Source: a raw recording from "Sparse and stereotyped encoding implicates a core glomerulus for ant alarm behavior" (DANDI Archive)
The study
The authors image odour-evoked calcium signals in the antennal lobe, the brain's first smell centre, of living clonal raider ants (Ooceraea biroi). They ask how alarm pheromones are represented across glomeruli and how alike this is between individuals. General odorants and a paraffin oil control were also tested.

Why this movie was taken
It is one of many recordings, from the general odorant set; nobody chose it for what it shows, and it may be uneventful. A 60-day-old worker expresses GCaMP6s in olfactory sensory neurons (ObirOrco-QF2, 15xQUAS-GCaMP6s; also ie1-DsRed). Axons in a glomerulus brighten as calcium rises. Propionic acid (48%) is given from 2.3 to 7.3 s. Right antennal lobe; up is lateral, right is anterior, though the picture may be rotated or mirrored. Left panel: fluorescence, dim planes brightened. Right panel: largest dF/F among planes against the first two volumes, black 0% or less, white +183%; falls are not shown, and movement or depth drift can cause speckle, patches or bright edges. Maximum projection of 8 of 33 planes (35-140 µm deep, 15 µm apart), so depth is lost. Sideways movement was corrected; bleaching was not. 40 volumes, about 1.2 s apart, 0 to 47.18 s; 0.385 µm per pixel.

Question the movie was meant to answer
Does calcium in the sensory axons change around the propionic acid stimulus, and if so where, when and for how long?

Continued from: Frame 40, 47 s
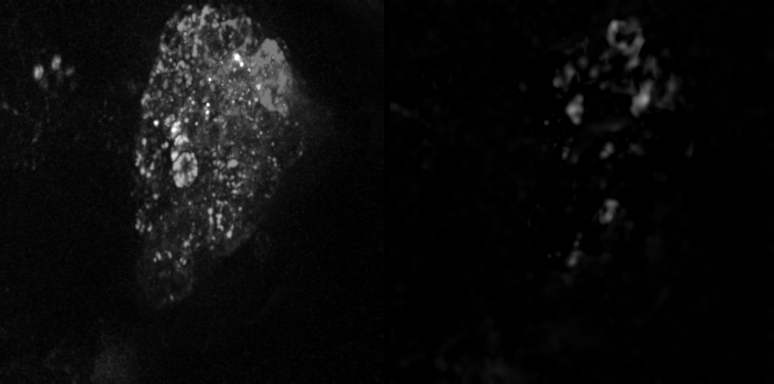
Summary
Olfactory sensory axons carry odour-evoked spikes into glomeruli, where calcium entry drives transmitter release onto unlabelled second-order neurons. GCaMP6s showed little change in these axons through 6 s, although propionic acid began at 2.3 s. From about 7 s, signal rose smoothly in one anterior-lateral patch, reaching about 90% above baseline at 12 s and nearly 120% near 19 s. It held until about 27 s and then fell slowly, to about 93% at 28 s, 55% at 39 s and 43% at 47 s. The lobe as a whole lost only about a tenth of its fluorescence, so bleaching cannot explain that fall; depth drift may add to it. A glomerulus-like ring appeared at this site as its signal grew.

The brain probably shifted in depth repeatedly, notably around 12-13, 27, 30-31, 35, 38 and 41-42 s, when anatomy and scattered dF/F changed together. An oval patch posterior to the first appeared only at 12 s, abruptly, with the first shift. A lateral-margin ring appeared late and persisted. The rounded glomerulus never clearly filled with signal.

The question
The movie answers this fairly well for one site. Calcium probably rose in the sensory axons of an anterior-lateral glomerulus, from about 7 s, near odour offset, with a peak near 19 s and incomplete recovery by 47 s. Most of its early growth preceded the first tissue shift. A second propionic acid trial in the same ant shows a patch at the same place, rising from about 8 s, peaking near 19 s and fading to about a third by 47 s, although the tissue moved at different times. The late start is not unusual: a related study of this line took the first five volumes as pre-response baseline and found a propionic acid response in one Orco-labelled glomerulus (PMC11265976), though I cannot say it is this one.

The oval is much less certain. In both trials it appears when the tissue shifts, at 12 s here and about 19 s in the repeat, so its timing follows movement rather than the odour. The lateral-margin ring at 38 and 47 s is probably drift. No broad rise across glomeruli accompanied the acid. An ethylpyrazine trial in this ant also lit a patch at about this place, so the site may not be selective for the acid, and without a paraffin oil control a response to the airflow cannot be excluded. Unlabelled neurons or unshown planes could hide other responses.

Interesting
1. The anterior-lateral response outlasts the odour by far longer than GCaMP6s normally takes to fade, and its slow time course repeats in a second trial. In flies, intense odour pulses can leave sensory neurons firing for seconds after offset (PMC4994068); this lasts longer. Lingering acid or prolonged receptor-neuron firing could cause it. I am fairly confident of the slow response, not of its cause. Odour concentration measured at the antenna together with antennal recordings would separate them.

2. The anterior-lateral patch and lateral-margin structure sometimes show bright rims and dim cores. Sensory terminals may concentrate at the glomerular edge, leaving the core to other neurites. I am fairly sure of the rings, less sure of their cause, since their visibility changes with depth. High-resolution stacks with synaptic and projection-neuron labels would test this.

3. The brain's apparent depth shifts recur after the odour. Body-muscle, gut or antennal movements may cause them, perhaps provoked by strong acid. I am fairly confident of movement, but not of an odour link, because the pre-odour period is so short. Behavioural video during long baselines, oil and acid trials would test that link.

